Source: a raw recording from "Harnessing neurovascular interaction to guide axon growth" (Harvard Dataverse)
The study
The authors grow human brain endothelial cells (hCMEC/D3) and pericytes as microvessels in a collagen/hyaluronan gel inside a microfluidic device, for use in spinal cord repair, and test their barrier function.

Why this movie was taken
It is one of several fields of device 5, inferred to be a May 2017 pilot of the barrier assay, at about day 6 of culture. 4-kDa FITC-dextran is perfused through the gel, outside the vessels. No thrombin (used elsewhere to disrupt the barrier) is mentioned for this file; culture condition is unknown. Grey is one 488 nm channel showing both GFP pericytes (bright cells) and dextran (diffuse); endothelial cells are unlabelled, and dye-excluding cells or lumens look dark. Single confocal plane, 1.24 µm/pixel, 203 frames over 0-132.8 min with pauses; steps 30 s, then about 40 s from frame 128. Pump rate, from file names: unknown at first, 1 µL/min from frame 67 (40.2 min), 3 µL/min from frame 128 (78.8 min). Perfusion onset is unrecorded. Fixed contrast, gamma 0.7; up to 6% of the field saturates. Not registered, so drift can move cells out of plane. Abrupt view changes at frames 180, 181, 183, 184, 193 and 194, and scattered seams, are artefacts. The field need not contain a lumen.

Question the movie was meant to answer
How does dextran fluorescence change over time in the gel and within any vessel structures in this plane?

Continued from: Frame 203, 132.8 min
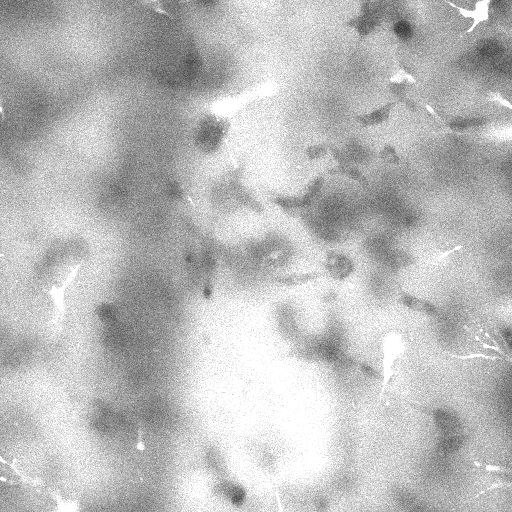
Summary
This gel models brain tissue around microvessels. GFP pericytes grip a collagen/hyaluronan matrix, unlabelled cells, presumably including endothelium, lie among them, and 4-kDa FITC-dextran percolates through the pores while intact membranes exclude it. Times here are acquisition times, which allow for the pauses. At 0.0 min the matrix was nearly free of signal. Dextran became detectable from about 11 minutes on the forked pericyte's side and about 22-25 on the far side. It then rose steadily, at practically the same rate under 1 µL/min (from 40.2 min) as under 3 µL/min (from 78.8 min), with no step at either change, and levelled off at about 112-118 min. From about 119 min a second, faster wave entered from the opposite, far side and crossed the field by about 130 min, reversing the gradient. Neighbouring fields surged a few minutes earlier, so a change in dye supply is likelier than focal drift; its cause is not recorded. As the gel filled, rounded, tapered and branching excluders emerged; the clearest stayed at a little under half the gel's brightness to 132.8 min, as intact cells would. Pericytes showed no clear migration. They moved together, in step with neighbouring fields, and most changes in their processes fit refocusing, although real thinning is not excluded.

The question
The movie answers this partly. For the gel, it shows a slow rise from one side, a plateau, then a rapid rise from the other: near black at 0.0 min, moderate at 53, higher at 97 and 119, and partly saturated at 132.8. It gives a trend rather than concentrations, because focal drift, fixed contrast and gamma all affect brightness. The low signal in one view at 118.6 min came from another part of the gel, probably another depth, not washout.

For vessels, it gives no answer. Discrete regions exclude dye from about 28 to 132.8 min, but none shows a continuous wall enclosing a lumen. The branching patch and the spot below the blurred pericyte brighten only in proportion to the gel, so neither shows slow filling; the light inside them is probably out-of-focus dye. The rimmed body near the central pericyte is more likely a rounded cell. Barrier permeability cannot be measured here.

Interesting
1. The many-branched pericyte sprays fine branches at 0.0 min into an area where dye-excluding patches lie at 97-132.8 min. It may be contacting unlabelled endothelial cells. Low to moderate confidence, since the plane shifted. Test: CD31 and junction staining with z-stacks of the same field.

2. Thin pericyte processes become beaded, as in the arched process at 53-119 min. Defocus is likelier, as a lost link returned at 126.4 min, but beads that stay sharp while links fade leave room for real thinning or light or flow stress. Low confidence. Test: registered z-stacks, a membrane dye, and unperfused and low-light controls.

3. Dextran reverses its gradient after about 119 min, crossing some 550 µm in about five minutes, roughly twice as far as diffusion would take it, so flow through the gel is probable. The reversal is well supported; its cause is not known. Signal also stays patchy, with a pale pocket beside the club-shaped pericyte and a dark band that moves with the cells when the view slides, so the band belongs to the gel or device, not the scanner. Test: log the pump and inlets, image the whole gel, and use collagen reflection, FRAP and a second dextran colour or size.

